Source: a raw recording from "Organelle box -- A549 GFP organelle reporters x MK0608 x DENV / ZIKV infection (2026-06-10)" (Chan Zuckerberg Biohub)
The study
Live A549 human lung adenocarcinoma cells carrying a GFP organelle marker and an mCherry virus reporter are filmed with or without dengue or Zika virus, and with MK-0608, a chemical inhibitor of viral genome replication, or its solvent DMSO.

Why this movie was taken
It is one of 16 fields of the dengue plus MK-0608 (30 µM) condition with this marker; companion movies show dengue with DMSO and uninfected cells with either treatment. Top left: GFP-SEC61B (endoplasmic reticulum), a maximum projection that may not span the whole cell depth. Top right: label-free phase, one plane. Bottom left: mCherry pAL40, a dengue infection sensor; from general knowledge, such sensors are anchored in the endoplasmic reticulum and move into the nucleus once cut by the viral protease. Bottom right: merge, GFP green, mCherry magenta. Spinning-disk confocal, 0.352 µm per pixel, fixed contrast, gamma 0.7; bright parts can saturate. Only four frames, at 0, 6, 12 and 18 h after the first; filming began a few hours after virus was added, dose not given. Cells can move, divide or detach unseen between frames. Bleaching, drift and focus are uncorrected.

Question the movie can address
In virus-exposed, drug-treated cells, what do the sensor signal, the endoplasmic reticulum marker and the cells do over 18 h?

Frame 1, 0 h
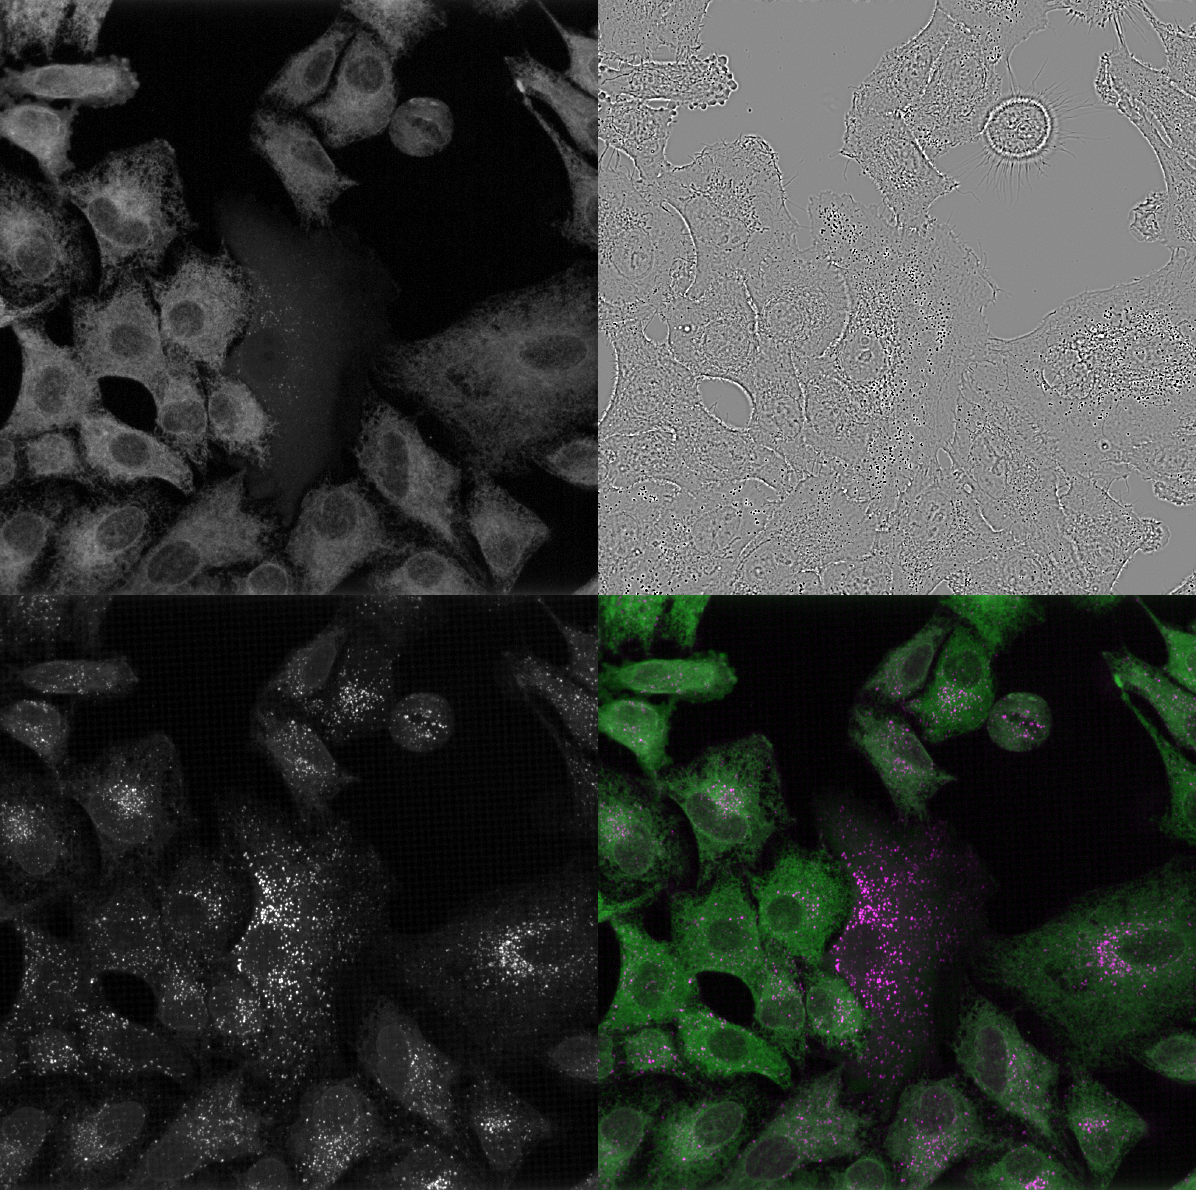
These A549 cells are lung-derived epithelial cells whose endoplasmic reticulum (ER) is the membrane dengue uses to make and process its polyprotein and build replication compartments. SEC61B, a translocon subunit, marks that ER. The sensor should stay ER-anchored until viral NS2B-NS3 protease cuts it, freeing mCherry to enter the nucleus. MK-0608, a nucleoside analogue, targets the viral polymerase, so it should limit new genomes and hence protease; translation of incoming genomes could still yield a little.

A few hours after virus addition, the cells show no clear sign of sensor cleavage: no nucleus stands out brightly in mCherry. Faint sensor signal fills the cytoplasm, while bright puncta cluster beside many nuclei. These are probably lysosomes, where mCherry resists degradation, though autofluorescent granules could contribute. One very large, flat cell has little SEC61B but abundant puncta, so puncta do not track marker expression; it may be a poor expresser or a senescent-like cell.

Elsewhere the ER looks ordinary, with nuclear-envelope rims, dense perinuclear membrane and a lacy periphery. The cells form spread patches with open space, and one rounded cell held by retraction fibres has an ER-poor central band, suggesting metaphase. Infection cannot be judged from this frame alone.

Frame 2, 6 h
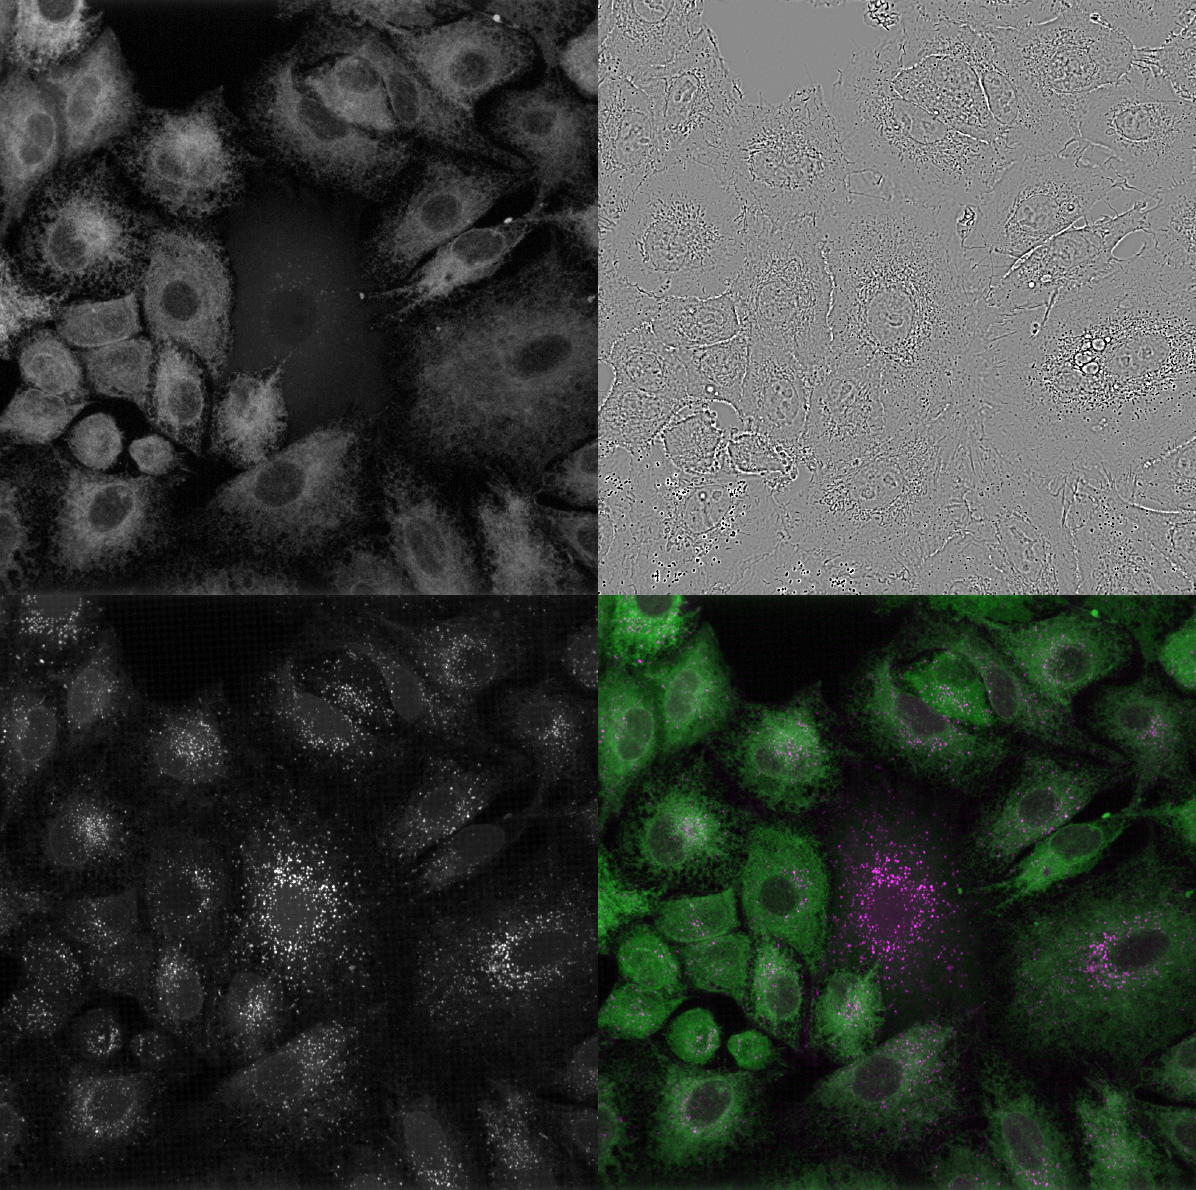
The cells are migrating and spreading into the free space, and hardly any nucleus shows sensor release. Most nuclei visible in mCherry are weak and similar to some at 0 h or in uninfected cells. The one hint is the large SEC61B-poor cell, whose nuclear mCherry has roughly doubled and now exceeds that of most of its cytoplasm, though blur from crowded puncta may contribute. In companion dengue fields without drug, about twenty nuclei per field have already filled by 6 h. The virus has therefore had time to make protease, so the quiet here fits MK-0608 holding replication back better than it fits too early a time.

The SEC61B-poor cell's nucleus now lies more centrally, ringed by puncta, as expected if lysosomes are carried inward along microtubules while the cell reshapes. In its large neighbour, small vacuoles already present beside the nucleus are larger and clearer in phase, perhaps swollen endosomes.

Spread cells keep nuclear-envelope rims and a lacy peripheral ER. The rounded cell is gone; it may have divided and respread among the flat cells nearby, but this was not captured. Two small, compact cells now sit side by side, possibly recent daughters or retracting cells.

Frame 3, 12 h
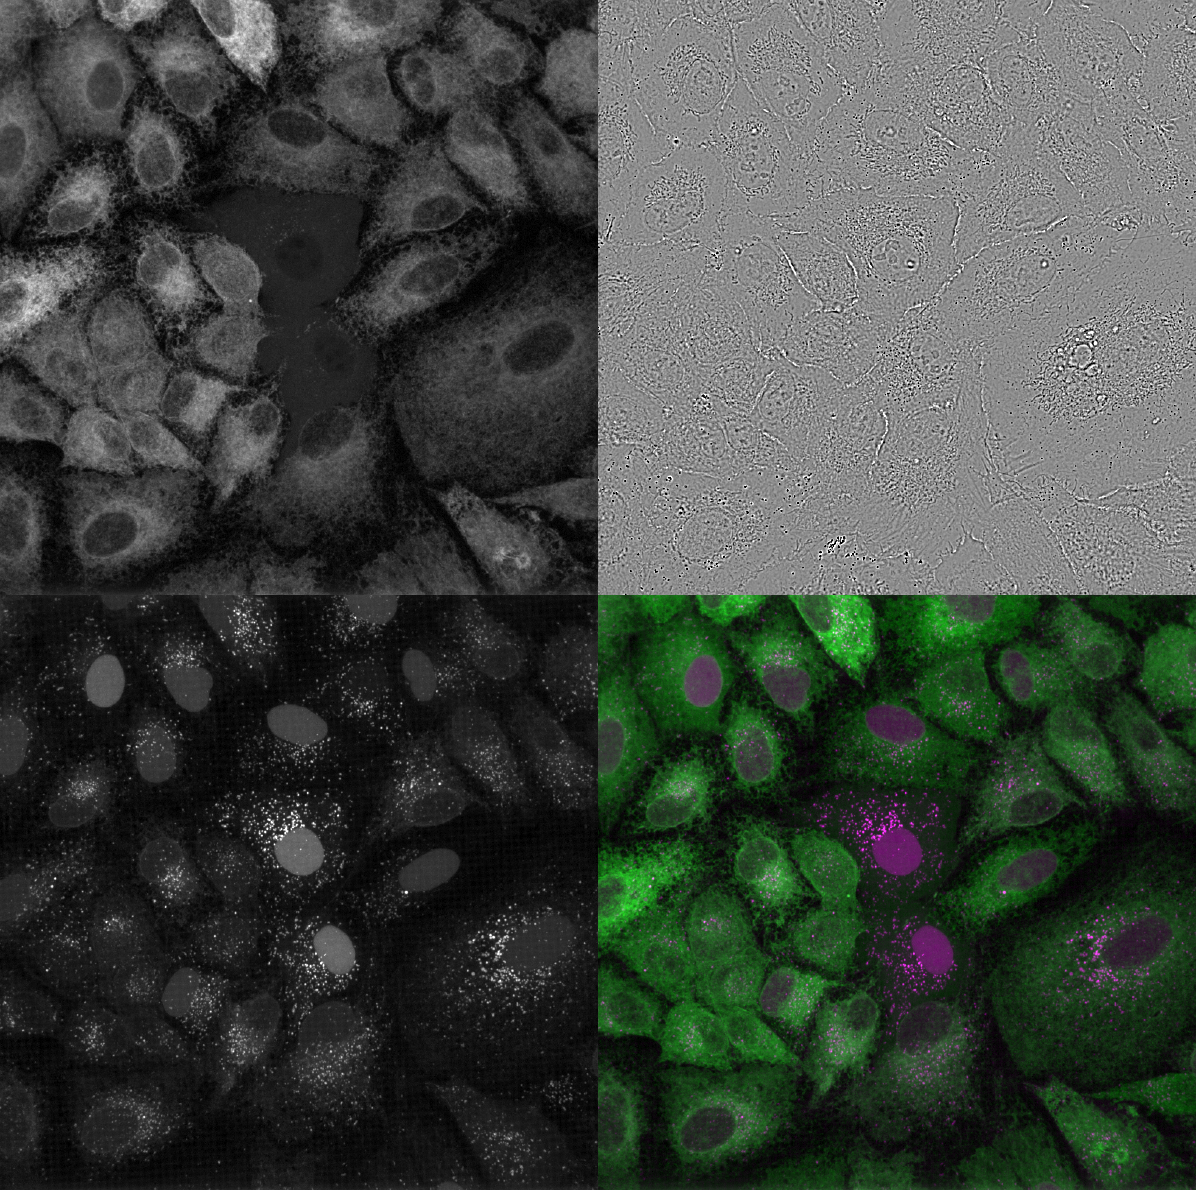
Viral protease has very probably become active in a subset of cells despite MK-0608: about ten nuclei now fill evenly with mCherry, as expected once cleaved sensor is free to enter them. Around the strongest nuclei the diffuse cytoplasmic signal has faded, so sensor is leaving the ER for the nucleus. Drug-independent leakage is unlikely, because companion uninfected cells with the same drug show no such filling at 12 h. Dengue fields without drug already have about forty filled nuclei each, so the inhibitor delays the response. Signal is strongest in two SEC61B-poor cells and weak or absent in many others, which could reflect infection timing, viral load or sensor expression. Translation of incoming genomes or incomplete polymerase inhibition could supply the protease.

The single SEC61B-poor cell has apparently divided, since two smaller cells sharing its low marker and abundant puncta occupy its place. This argues against my senescence suggestion. Their similarly bright nuclei fit shared inheritance of virus and sensor. Puncta persist beside filled nuclei, so that mCherry pool was not simply released.

Most ER stays lacy, including in positive cells, whereas many undrugged infected cells now carry dense ER masses beside the nucleus. Neighbours have closed the gap, and the vacuolated cell survives.

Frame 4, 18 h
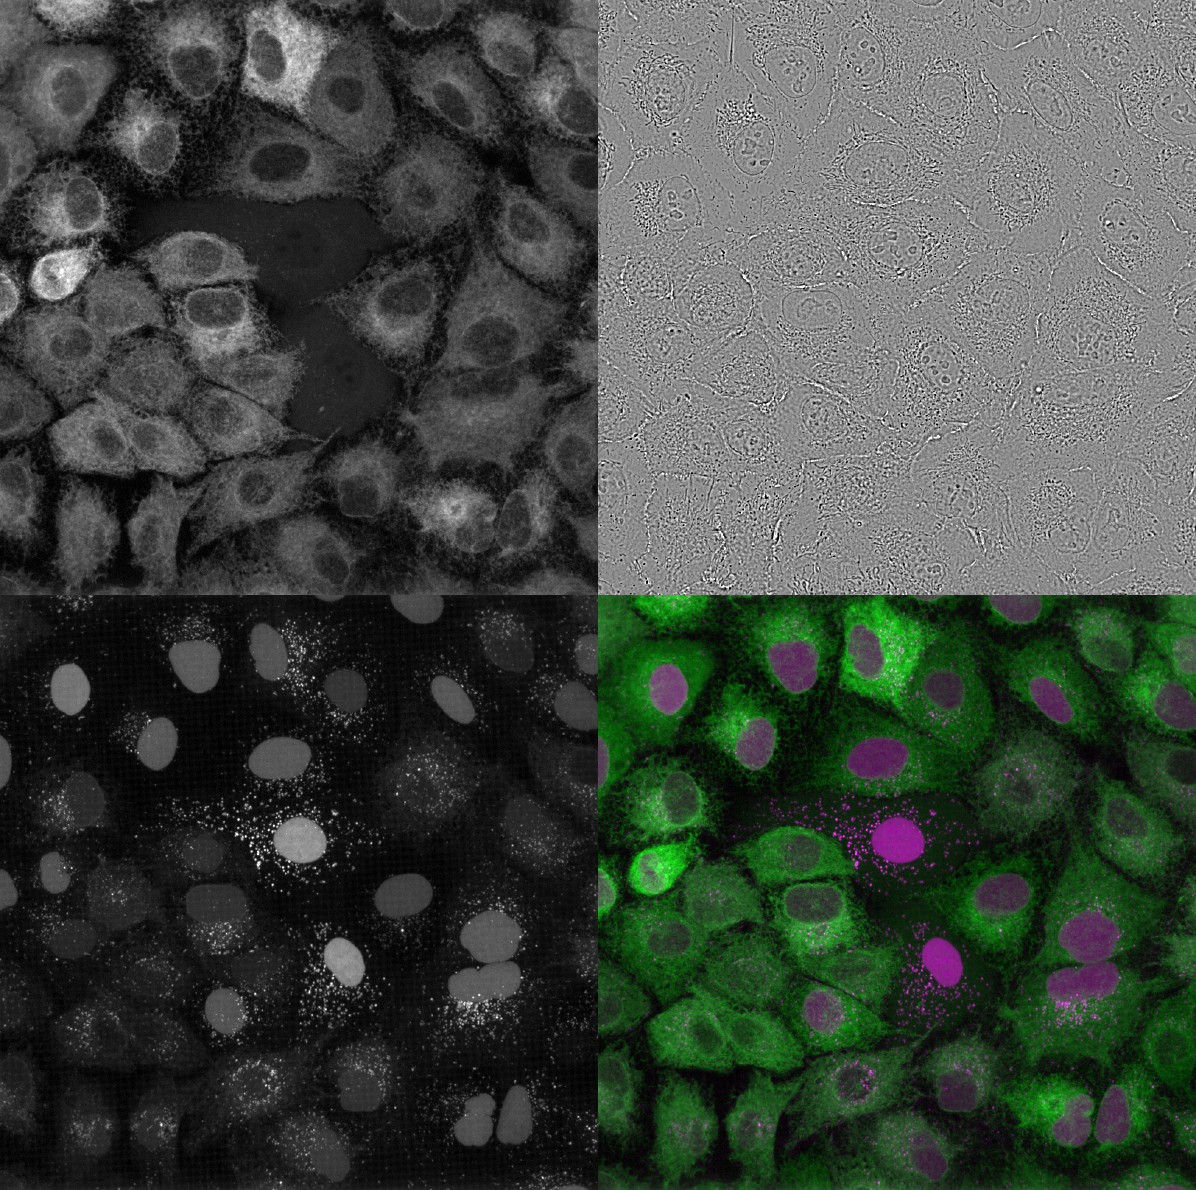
Free mCherry keeps accumulating in nuclei: about twenty now stand out, twice as many as at 12 h, and the SEC61B-poor pair's nuclei have brightened about 1.6-fold while diffuse cytoplasmic sensor around filled nuclei has nearly gone. Companion uninfected cells, with or without drug, still show no comparable filling, so the release very probably depends on infection and viral protease. Because mCherry is stable, a low, constant cleavage rate could produce this rise, so it does not show that dengue is replicating freely past MK-0608. In undrugged dengue fields nearly all nuclei have filled, whereas the compact cluster bordering the SEC61B-poor pair stays mostly weak here. The cell-to-cell grading may partly reflect sensor expression, since puncta-rich cells tend to have the brightest nuclei.

The giant vacuolated cell has apparently divided: its area now holds two abutting sensor-positive nuclei, one elongated and lobed, with puncta on their outer sides. A phase-visible border runs between them, though incomplete separation remains possible. Its large vacuoles are no longer evident, so they were probably not a terminal change.

The ER stays lacy with nuclear rims in most cells, positive ones included, and largely lacks the dense juxtanuclear masses common in undrugged infected cells. One small, compact SEC61B-bright cell may be stressed or recently divided, but there is no widespread cell death.

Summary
Dengue builds its replication compartments on the ER, which SEC61B marks. Its protease should cut the ER-anchored sensor and release mCherry into nuclei, while MK-0608 should limit new genomes and so further protease. At 0 h the cells showed no clear nuclear filling, only faint cytoplasmic sensor and perinuclear puncta, probably lysosomal and also present in uninfected cells. At 6 h cells had spread into open space and nuclear mCherry was still weak, with a first hint in one SEC61B-poor cell. By 12 h about ten nuclei had filled evenly, most strongly in two SEC61B-poor cells that had apparently arisen by division of that cell. By 18 h about twenty were filled, to graded levels, and diffuse cytoplasmic sensor around them had faded, while much of a compact cell cluster stayed weak. The vacuolated giant cell had by then apparently divided too. Cells closed most gaps and showed no widespread death, and most kept lacy ER with nuclear-envelope rims. Clear sensor release therefore began between about 6 and 12 h and accumulated afterwards. Companion fields point to viral protease as the cause: uninfected cells with or without drug showed no comparable filling.

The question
The movie answers the descriptive question clearly within this field: nuclear mCherry is weak at 0 and 6 h, clear in a subset at 12 h and more widespread at 18 h, while the ER keeps its general organization and the cells migrate, apparently divide and fill the space. The companions largely answer the cause. Two dengue fields without drug had about twenty filled nuclei each by 6 h and over forty by 12 h, so with MK-0608 release came roughly 6 h later and weaker. It was not abolished: in another drug field most nuclei had filled by 18 h, though more dimly. Dense ER masses beside nuclei, common without drug by 12 h, were nearly absent in both drug fields; in other work such perinuclear ER concentrations are dengue and Zika replication compartments [PMC10754076]. The drug therefore probably slows replication and its membrane remodelling more than it prevents the first protease activity. Reported half-effective doses of 7-deaza-2′-C-methyladenosine (MK-0608) against flaviviruses including dengue are 5–15 µM [PMC4862633], so incomplete inhibition at 30 µM is plausible. The reporter cannot separate that from translation of incoming genomes, because stable mCherry accumulates, and only one well per condition was compared.

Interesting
First, in a few cells near the field's edge, SEC61B is concentrated beside an indented, sensor-positive nucleus at 18 h, and a cell there had ring-like ER structures at 12 h. This could be an early dengue replication compartment, though some uninfected cells also concentrate ER beside the nucleus. I am unsure, including whether it is the same cell; staining for NS3 and double-stranded RNA, with electron microscopy, would test it.

Second, the SEC61B-poor pair has the brightest nuclei, but low marker is probably not the reason. Across filled nuclei at 18 h, brightness did not follow SEC61B level, here or in another drug field, but rose with sensor puncta, clearly here and weakly there. High sensor expression, already suggested by the parent cell's puncta at 0 h, is the likelier cause, though greater susceptibility remains possible; measuring total sensor and viral RNA per cell would separate these.

Third, neighbouring cells differ: the compact cluster stays mostly weak beside strongly positive cells, whereas nearly all cells turn positive without drug. The drug may therefore expose differences in viral entry, drug activation or antiviral signalling, or low sensor expression may hide infection. The pattern is fairly clear, its cause unknown; lineage tracking with denser imaging, then viral RNA and interferon-response staining, would help.

